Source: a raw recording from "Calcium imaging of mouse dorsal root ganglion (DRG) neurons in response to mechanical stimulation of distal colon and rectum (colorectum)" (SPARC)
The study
The authors keep the mouse distal colon and rectum (colorectum) connected by its nerves to the DRGs ex vivo, and image sensory neurons while stimulating the gut mechanically or chemically, to characterise colorectal afferents and map where they lie across ganglia.

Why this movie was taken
It is one of many recordings, collected to test single neurons for responses to colorectal stimuli; nobody chose it for what it shows. It shows the T12 DRG of mouse 20201008 (saline group). VGLUT2 sensory neurons express GCaMP6f (brighter when calcium rises); widefield. The file name gives the stimulus as graded colorectal distension (15 to 60 mmHg steps); onset times are not recorded. Only a small share of the neurons serve the colon. Left: fluorescence, reduced in size. Right: same field, aligned, each spot's rise over its baseline relative to its surroundings (black none, white 9%), lightly smoothed; it hides field-wide changes, and focus shifts, movement or debris can light it up. Rings or crescents there during shifts are probably dust. 175 frames, one kept in 7 of 1225, so brief events can be missed. No time stamps (complete recordings of this series last about 30 to 35 s); scale unknown.

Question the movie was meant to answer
Do any neurons in this ganglion change their calcium signal during colorectal distension, and if so which, when and how often?

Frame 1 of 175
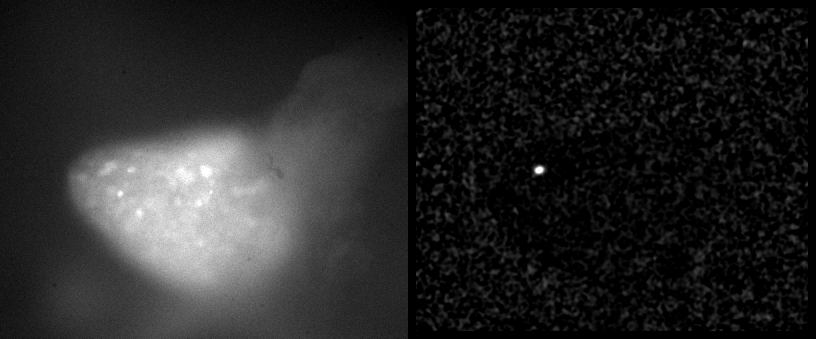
The T12 ganglion holds the cell bodies of sensory neurons whose axons split, one branch running to the periphery and the other into the spinal cord. Colorectal afferents are a small minority here; most of the neighbours probably serve skin, muscle or other viscera. When the gut wall stretches, mechanically gated channels in the afferent endings depolarise them, and spikes travel up the nerve and invade the soma. There, voltage-gated calcium channels open, and GCaMP6f brightens within a fraction of a second, then fades over roughly a second as calcium is cleared. Stepped distension should therefore show which neurons respond and at what pressure, low-threshold cells first.

At the start, the ganglion is almost entirely quiet. A dozen or so somata stand out against diffuse out-of-focus glow, but steady brightness may reflect more GCaMP, shallower position or high resting calcium rather than firing. One neuron near the tapered end is the exception: it already sits well above its own baseline, and the signal is compact and coincides with a small bright soma. It has probably fired just before or as recording began. With distension onset unknown, this could be ongoing activity, a response already under way, or slow decay from an earlier event; its next changes should help separate these.

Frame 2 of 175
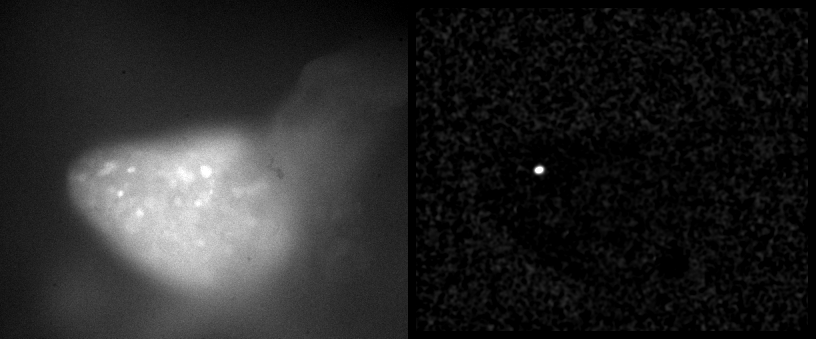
The active neuron near the tapered end is still gaining a little calcium: its soma brightens slightly against its surroundings between the two frames, and no other soma has joined it. If the recording lasts the usual 30 to 35 s, only about 0.2 s has passed. A cell simply clearing calcium after an earlier burst should dim, so even this small rise hints that spikes are still arriving, although one step barely exceeds noise. The relative signal is near its display ceiling and shows little of the change.

The rest of the ganglion shows only faint flicker, which also covers the tissue-free surroundings and is therefore camera noise. The other bright somata are not rising above their own baselines, which fits the view that their steady brightness reflects expression, depth or resting calcium rather than new spikes. Nothing here yet ties the active cell to distension.

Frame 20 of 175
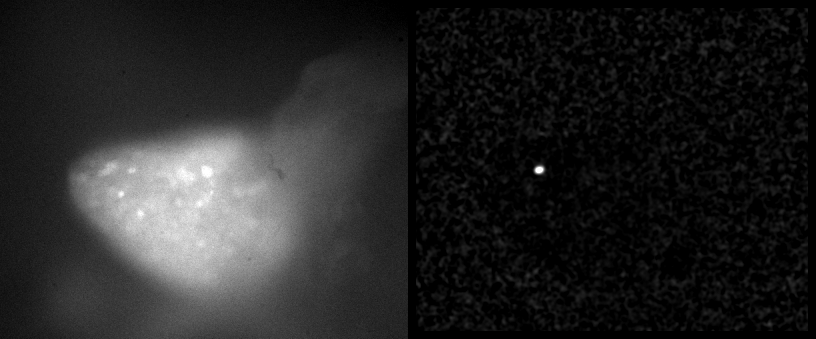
The active neuron keeps firing, but unevenly. Its calcium falls by about two-fifths over roughly 2 s, then within about 0.4 s regains some two-thirds of the loss, at the usual recording length. The display ceiling hides most of this swing, which is plain in the soma's own fluorescence. Clearance or slow mitochondrial release would not reverse like this, so fresh spikes have topped the calcium up, and a single burst before the start cannot explain the 3 to 3.5 s of raised signal.

The ganglion is also tugged slightly sideways near frame 8 and stays displaced. A sudden, held pull of this kind could be a distension step transmitted through the attached nerve, though nothing yet confirms it. The neuron was already active before the tug and dims rather than brightens in the second after it, so it does not behave like a simple stretch-excited afferent. No other soma rises above noise, so the tug recruits no visible responder.

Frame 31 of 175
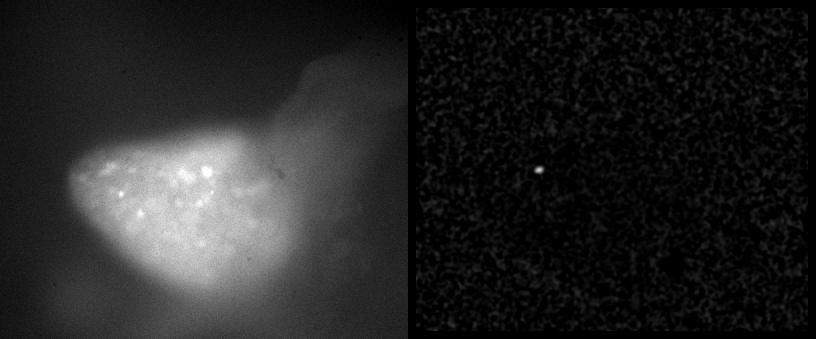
The active neuron is now clearing its calcium. Its signal halves over roughly 1.7 s, at the usual recording length, and has dropped below the display ceiling, though it still stands well above noise. The same soma has nearly sunk into the surrounding glow in the fluorescence, while its bright neighbours have not changed, so much of its brightness came from raised calcium and not simply high GCaMP expression.

The fall pauses briefly halfway, with a slight rebound, before it resumes more steeply. Residual spikes probably interrupted the clearance, so the overall slowness need not mean a heavily loaded soma or mitochondrial release. Spiking has now slowed sharply, and pumps and exchangers are outpacing entry.

The ganglion stays displaced throughout. If the tug was a distension step, this neuron's calcium is falling while pressure is still held, as an adapting afferent's might, or that of a cell driven by something else. No other neuron joins in.

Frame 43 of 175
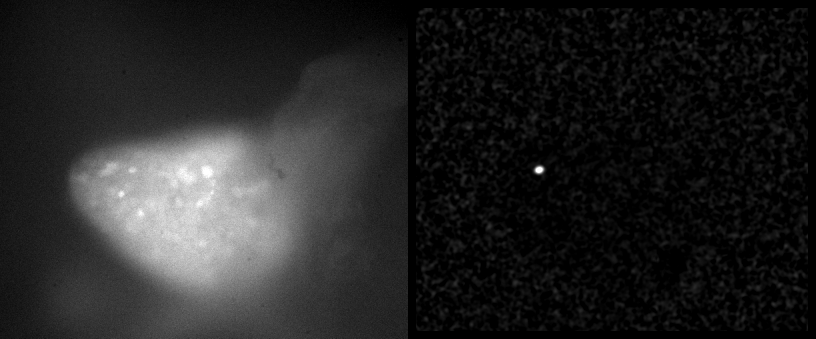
The same neuron has fired again. Its calcium falls a little further at first, then turns upward and climbs for about 1.3 s, at the usual recording length, to nearly its opening peak; by the current frame it has already slipped back by about a fifth, although the display ceiling hides this. Mitochondrial release can slow a decay but would hardly drive a rise this large, so new entry through voltage-gated channels is the better explanation. A single spike brightens GCaMP6f within a fraction of a second, so the slower climb suggests a train of spikes whose calcium adds up.

The ganglion springs back at frame 32 and is tugged again, a little farther, from frame 41. A held pull, a release and a stronger pull fit graded distension, and another recording of this ganglion moves at the same points, as a programmed stimulus would. The neuron starts to climb about 0.5 s after the release and peaks as the next pull begins. That suits a response to release, a rebound gut contraction or intrinsic bursting better than simple excitation by stretch. Neighbouring somata are unchanged, so movement is unlikely to mimic the rise.

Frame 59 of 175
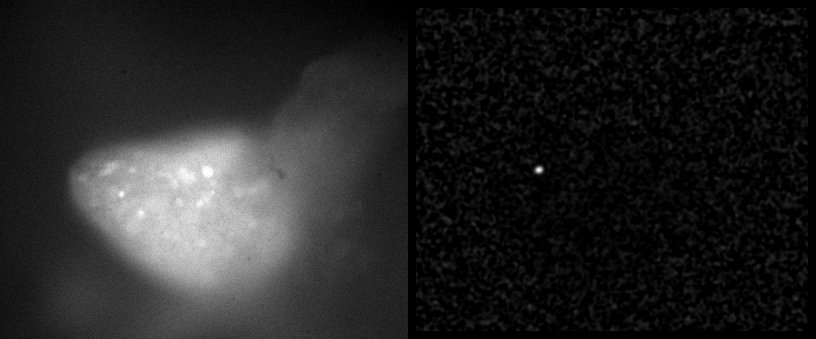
The active neuron's calcium sags, rebounds and then begins to clear. In the soma's fluorescence it dips over the first 0.7 s or so, stays lower for about half a second, jumps back almost to its peak near frame 52, then falls by nearly half by the current frame, with one small bump on the way. The relative signal looks like a plateau only because it is clipped. Entry was therefore not steadily balanced by pumps and exchangers: spiking slowed, surged again and has now slowed sharply.

The ganglion stays displaced by the second pull all this time. The sag soon after a pull, followed by a rebound some 2 s into it and a decline while it is held, repeats what the first pull brought. That repetition hints that the neuron's firing is timed by the stimulus, but an intrinsic rhythm of about 3 s between upturns would look similar. The other bright somata remain within noise.

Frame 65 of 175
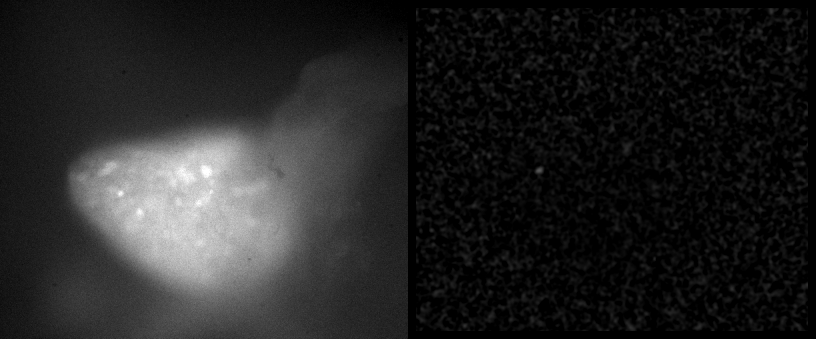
The active neuron is now clearing the calcium from its second bout, which points to a near stop in firing. Its signal falls at every step, faster at first and then more gently, to about a third of its level at the last note in some 1.1 s at the usual recording length, and the soma fades back into the glow. A decelerating fall with no upward step is what pumps and exchangers produce once voltage-gated entry ends, and its time constant of 1.0 to 1.2 s matches the steep end of the first bout. It is not yet back at baseline.

A second neuron may be starting to respond. A faint, round patch near the largest bright soma begins to brighten before the ganglion springs back at the current frame, so the shift did not create it. It is a disc two to three times wider than the active soma, as an out-of-focus cell would appear; at another focal plane a sharper soma lights up in this place. A still fainter, broader brightening begins near the margin of the broad end. Both start about 3 s into the second pull, as higher-threshold afferents might.

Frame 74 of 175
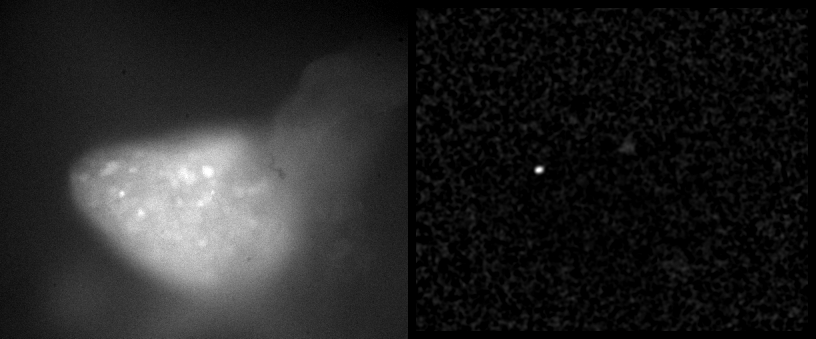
The same neuron is firing again, beginning a third bout. Its calcium stays low for the first 0.4 s or so, then climbs unevenly over about 1.3 s, at the usual recording length, to only about half its previous peak. The stepped climb suggests spikes arriving faster than pumps can clear their calcium, but fewer than before. It again starts about half a second after the ganglion springs back, before the next pull, so a link to pressure release gains support. Counting the rebounds within bouts, its four main upturns are about 3 s apart, so a slow intrinsic rhythm also remains possible.

The patch near the largest bright soma roughly doubles, starting just before the ganglion is pulled again at frame 74, and the broader one near the broad end strengthens at about the same time. Both are round, do not track the tissue's position and recur as clearer somata at another focal plane, so they are most probably out-of-focus neurons now loading calcium. Brightening together suggests a shared drive, perhaps the renewed distension.

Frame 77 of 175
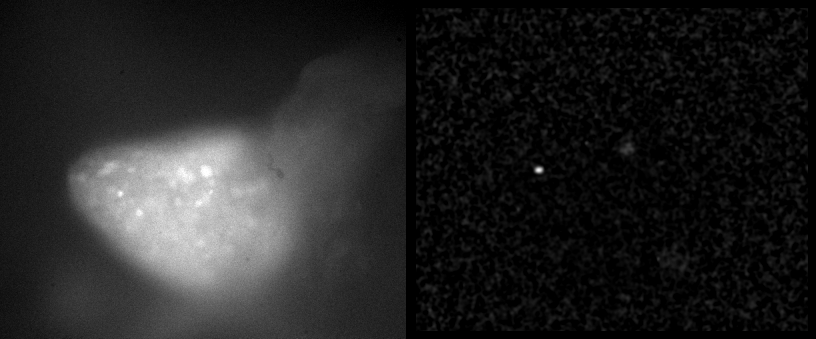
The active neuron has stopped gaining calcium, and its third bout has passed a first peak. In the soma's fluorescence the signal tops out at about two-thirds of the second bout's peak, then drops by about a third within 0.4 s, at the usual recording length. Voltage-gated entry no longer exceeds removal by pumps and exchangers, as expected if spiking has slowed. The drop follows the start of the third pull on the ganglion, as a sag followed the earlier pulls. That pull is clearly larger than the first two, yet the neuron's peak is smaller, so its output does not grow with what is probably rising pressure.

The patch near the largest soma holds its new level, and the broader one near the broad end stays raised, each round and fixed in the tissue. Out-of-focus neurons kept active during the pull would look like this; movement of the ganglion would give paired bright and dark edges.

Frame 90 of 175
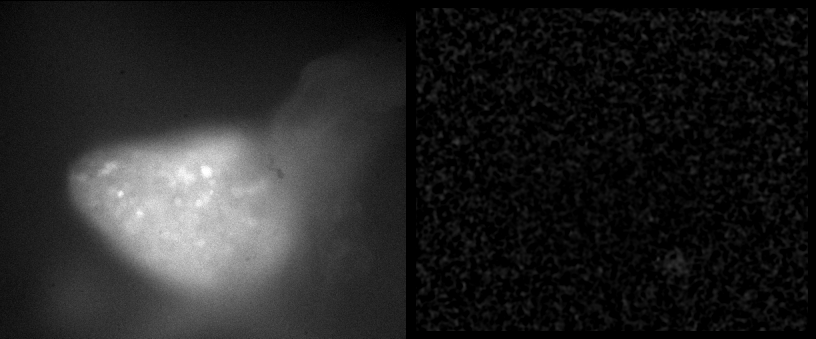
The active neuron briefly regains calcium, then stops firing, or nearly so. A small rebound over the first 0.4 s, at the usual recording length, suggests a few more spikes; the signal then falls with a time constant of about 1 s and has almost reached baseline, while the soma fades from the fluorescence and its neighbours stay bright. The pace resembles the steep ends of the first two bouts, so pumps and exchangers seem to be working as before and only the spiking has changed. The ganglion remains displaced by the third pull, so the neuron has gone quiet while the stimulus is probably still on.

The two blurred cells now part company. The patch near the largest soma peaks a second time and then clears most of its rise within about a second, as a neuron that has stopped firing would. The one near the broad end keeps strengthening a little. Neither change comes with a matching change in the tissue's position, which again favours calcium over movement.

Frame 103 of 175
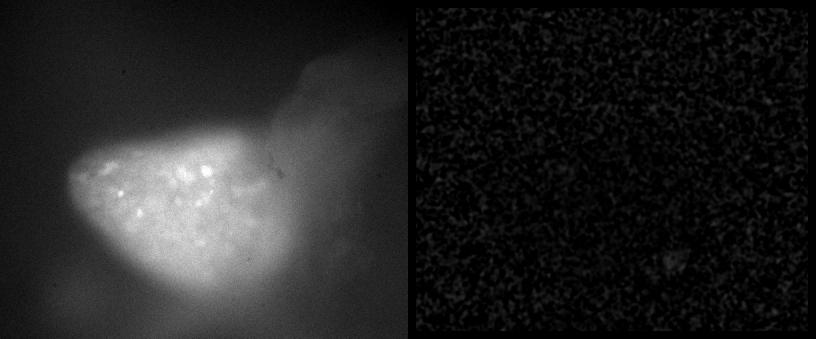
The previously active neuron clears the last of its calcium over about the first second, at the usual recording length, and then stays at baseline. The ganglion springs back from its third pull near frame 98, yet this time no bout follows. After the first two releases the neuron was climbing within about half a second; now only traces at the limit of noise appear, which might be isolated spikes. Whatever drove it after release has adapted or ended, or an intrinsic burst generator has run down.

The patch near the largest soma brightens weakly once more, then fades to about noise as the third pull ends. The broad disc near the broad end holds its level through the release, so it depends neither on tissue position nor directly on the pull. A deep neuron with prolonged firing, or with calcium slow to clear, would behave this way. Its likely counterpart at another focal plane also rises late and stays raised, which makes a lasting calcium response more probable than a focus change.

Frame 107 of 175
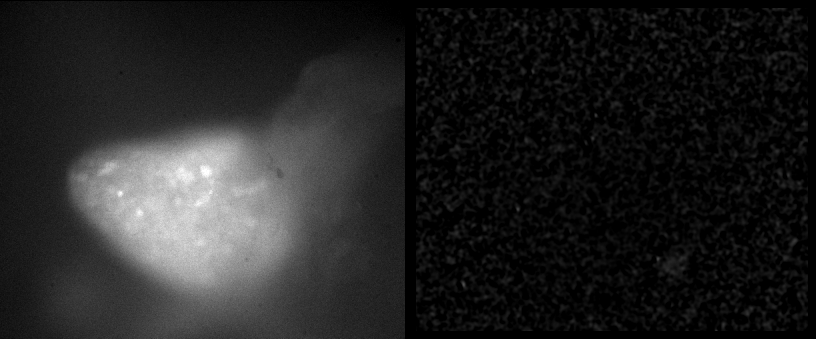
The previously active neuron stays silent for roughly another 0.7 s at the usual recording length, taking its pause past 3 s. No compact rise returns at its soma near the tapered end, and pumps and exchangers are holding its calcium near rest.

The ganglion is pulled again at frame 106, farther than in any earlier pull. Coming after three pulls of growing size, this is probably the strongest distension step, felt through the attached nerve. It has only just begun, and no neuron yet answers it: the patch near the largest soma stays quiet, and the broad disc near the broad end is unchanged, still raised from before. The tiny specks that appear lie partly beyond the ganglion's edge, where there are no somata, so they are dust on the optics, which seems to move because the tissue has been pulled.

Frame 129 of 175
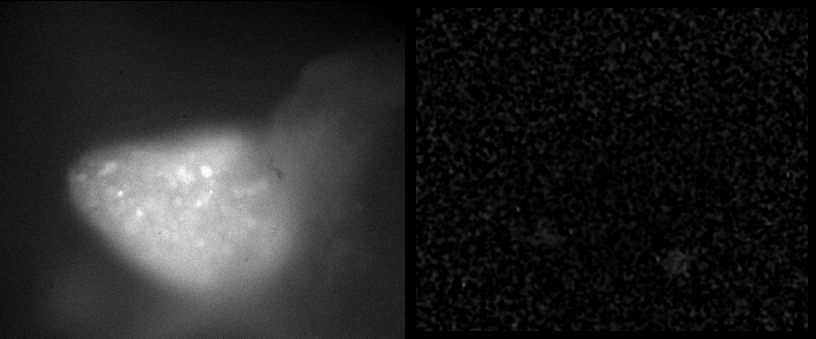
The once-active neuron stays silent for about another 4 s at the usual recording length, stretching its pause to roughly 7 s. The fourth and largest pull on the ganglion lasts through this whole interval, so the neuron is quiet during what is probably the highest pressure. In lumbosacral ganglia, low-threshold muscular colorectal afferents fire at every pressure step and high-threshold ones at the noxious levels [PMC6513768]; a cell active before the first step and silent in the last resembles neither, unless it has adapted fully.

The broad disc near the broad end holds its raised level, as a deep neuron with sustained calcium would, while the patch near the largest soma stays quiet. Near the end of the pull, a third blurred disc appears well inside the ganglion's lower margin and builds over the last few frames. It begins while the tissue is still, and may be a deep neuron starting to fire.

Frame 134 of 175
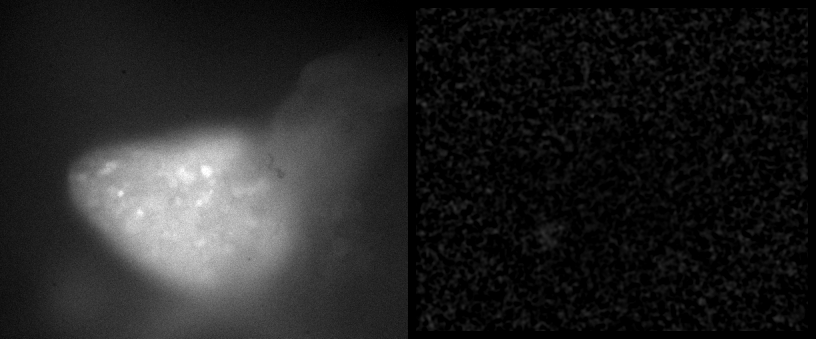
The once-active neuron stays silent for about another second at the usual recording length, taking its pause to roughly 8 s. The ganglion springs back from its largest pull at frame 130, and still no bout follows, so the rises seen after the first two releases are not a fixed response to release.

The two blurred discs change in opposite directions. The one near the broad end loses about a third of its rise just after the release, as a deep neuron whose drive has weakened would; it dips toward noise on the display but is still raised in the fluorescence. The one inside the lower margin goes on brightening to a peak within the first half-second and then holds. A fast rise over well under a second, already under way before the tissue moved, is more like a calcium transient than a shift of tissue or focus, though no soma outline confirms it.

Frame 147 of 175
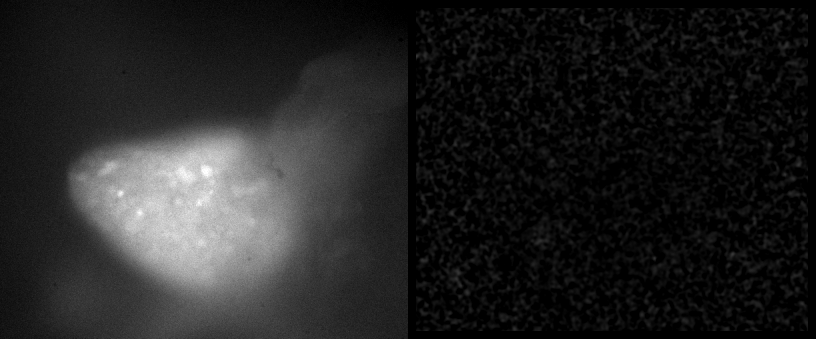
The once-active neuron remains silent, its pause now a little over 10 s at the usual recording length. One faint speck in its region barely clears the noise and is gone within about 0.4 s; an isolated spike might just leave such a trace, but it is too weak to count.

The blurred cells are clearing calcium. The disc near the broad end holds for about a second and then declines gradually, to about half its earlier plateau. The one inside the lower margin fades steadily over the whole interval and has lost roughly half its peak. A quick rise followed by a decline lasting seconds is the usual form of a calcium signal after spiking slows. The ganglion stays still after its release, so tissue movement cannot easily drive either fade. Both cells seem to be recovering after the last pull, but the lower one has no confirmed soma and remains a possible responder only.

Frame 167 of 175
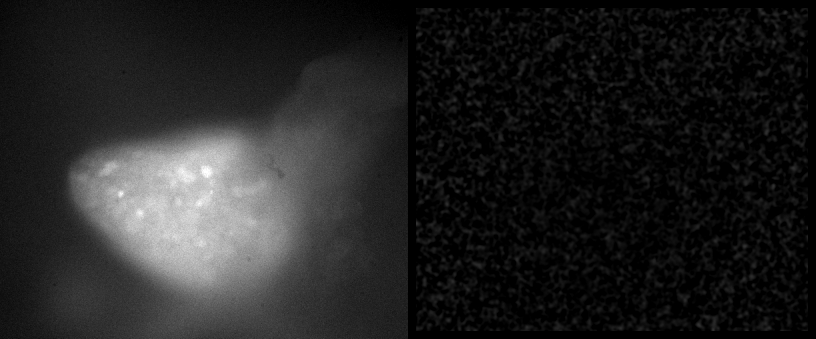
The ganglion is returning to rest. The once-active neuron stays at baseline for almost another 4 s at the usual recording length, taking its pause to about 14 s. That is more than twice the 6 s or so between the onsets of its bouts, so they look like an episode that ended, not part of a lasting rhythm. No further pull moves the ganglion, so the distension sequence has probably finished.

The disc inside the lower margin fades into noise over about 2.5 s, completing a rise and decay of roughly 6 s. This suits a deep neuron's calcium transient better than a focus change, which would not decay so smoothly. The one near the broad end fades from view on the relative display, although its fluorescence stays modestly above where it began; slow drift or incomplete clearance could explain that. The sharply focused bright somata remain within noise, though isolated spikes or neurons firing steadily throughout could escape this measure.

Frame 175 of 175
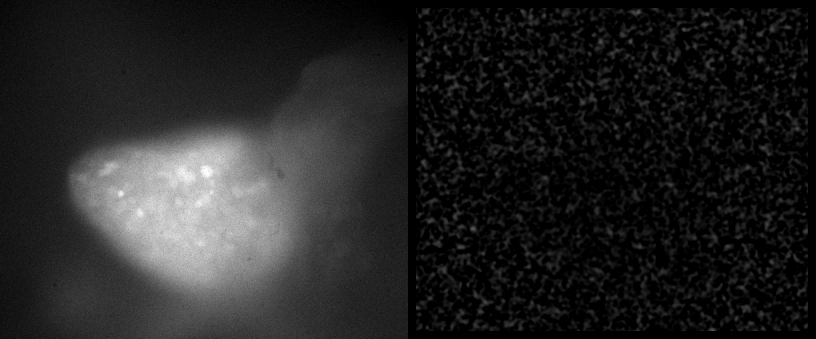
The ganglion ends the recording almost silent: over the last 1.5 s, at the usual recording length, the once-active neuron stays at baseline, making its pause about 16 s. The blurred patch near the largest soma brightens faintly once more and is gone by the end, perhaps a few late spikes. The brightening in the final frame is fine-grained and extends into the tissue-free surroundings, so it is noise.

The movie shows one sharply resolved responder, a small neuron near the tapered end with three bouts of raised calcium, and two probable out-of-focus responders, near the largest soma and near the broad end, plus a possible third inside the lower margin. Four held pulls of growing size probably mark the distension steps. The resolved neuron was active before the first and silent through the last, so it does not encode rising pressure; release, adaptation or spontaneous bursting could explain it. The blurred cells joined from the second pull onward and are the better candidates for distension-sensitive afferents, though their target organ is unproven.

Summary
The T12 ganglion houses sensory somata whose peripheral endings fire when their target tissue is stretched or otherwise excited. Spikes invading a soma open voltage-gated calcium channels, so GCaMP6f brightens; pumps and exchangers then restore rest. Times assume a 30 to 35 s recording.

The ganglion was pulled sideways four times, each pull held for about 4.5 s and larger than the last (frames 8 to 31, 41 to 64, 74 to 97 and 106 to 129). A second recording of the same ganglion, also during distension, moves at the same frames. These pulls are probably the four pressure steps, which in earlier work by this approach were 5 s long [PMC6513768].

One small neuron near the tapered end produced three bouts of raised calcium. The first was under way before the first pull, dipped and recovered, and waned by about 6 s. The second climbed after the first release to a peak near 7.5 s, dipped, recovered near 9.5 s and fell. The third, about two-thirds as large, followed the second release and cleared by about 17 s. The neuron was then silent for about 16 s, through the largest pull. Two blurred discs, probably out-of-focus neurons, brightened from about 3 s into the second pull; one faded as the third pull ended, and the other stayed raised until after the fourth. A third disc rose at the end of the fourth pull and faded over several seconds.

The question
Yes, calcium changed in at least one neuron and probably in three; that distension caused it is likely for some but unproven. The resolved neuron was high at frame 1, high again at frame 43, in its third bout at frame 77, and at baseline in frames 129 and 175. It had three bouts, the two with visible onsets both starting about half a second after a release, and none around the largest pull. In the other recording it shows no such bouts, though focus differs. It is therefore a poor candidate for a pressure-coding afferent. The two blurred cells, near the largest bright soma (clear at frame 80) and near the broad end (frame 103), light up at the same places, sharper and brighter, in that other recording. They joined at the second or third step, but their timing differs between recordings. The third disc (frame 134) was not repeated there and is only a possible responder. Pressure was not recorded, so step timing is inferred from movement, and brief, weak or field-wide activity could have been missed.

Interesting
1. The resolved neuron climbs after the first two releases and sags soon after each of the first three pulls. Release-sensitive endings, rebound gut contractions or an intrinsic rhythm (its four upturns are about 3 s apart) could produce this. The bouts are certain; the link to release is tentative, since the third and fourth releases brought none. Varying the step length while recording pressure, then cutting the colonic nerve, would separate these.

2. The blurred cells outlast or ignore individual steps: the one near the broad end stays raised across the third release and falls only gradually after the fourth. High-threshold afferents with after-discharge, or slow calcium clearance in deep somata, could explain this. I am fairly confident that these are neurons, less so of their class. Focusing on them during repeated distension, and tracing from the colon, would test it.

3. The resolved responder nearly vanished into the glow at rest, while steadily bright somata never responded. Resting brightness may reflect GCaMP level, depth or high resting calcium, so choosing cells by brightness would miss such responders. I am fairly confident of the contrast, not its cause. Ratiometric calcium imaging and high-potassium depolarisation would distinguish unresponsive cells from merely unstimulated ones.

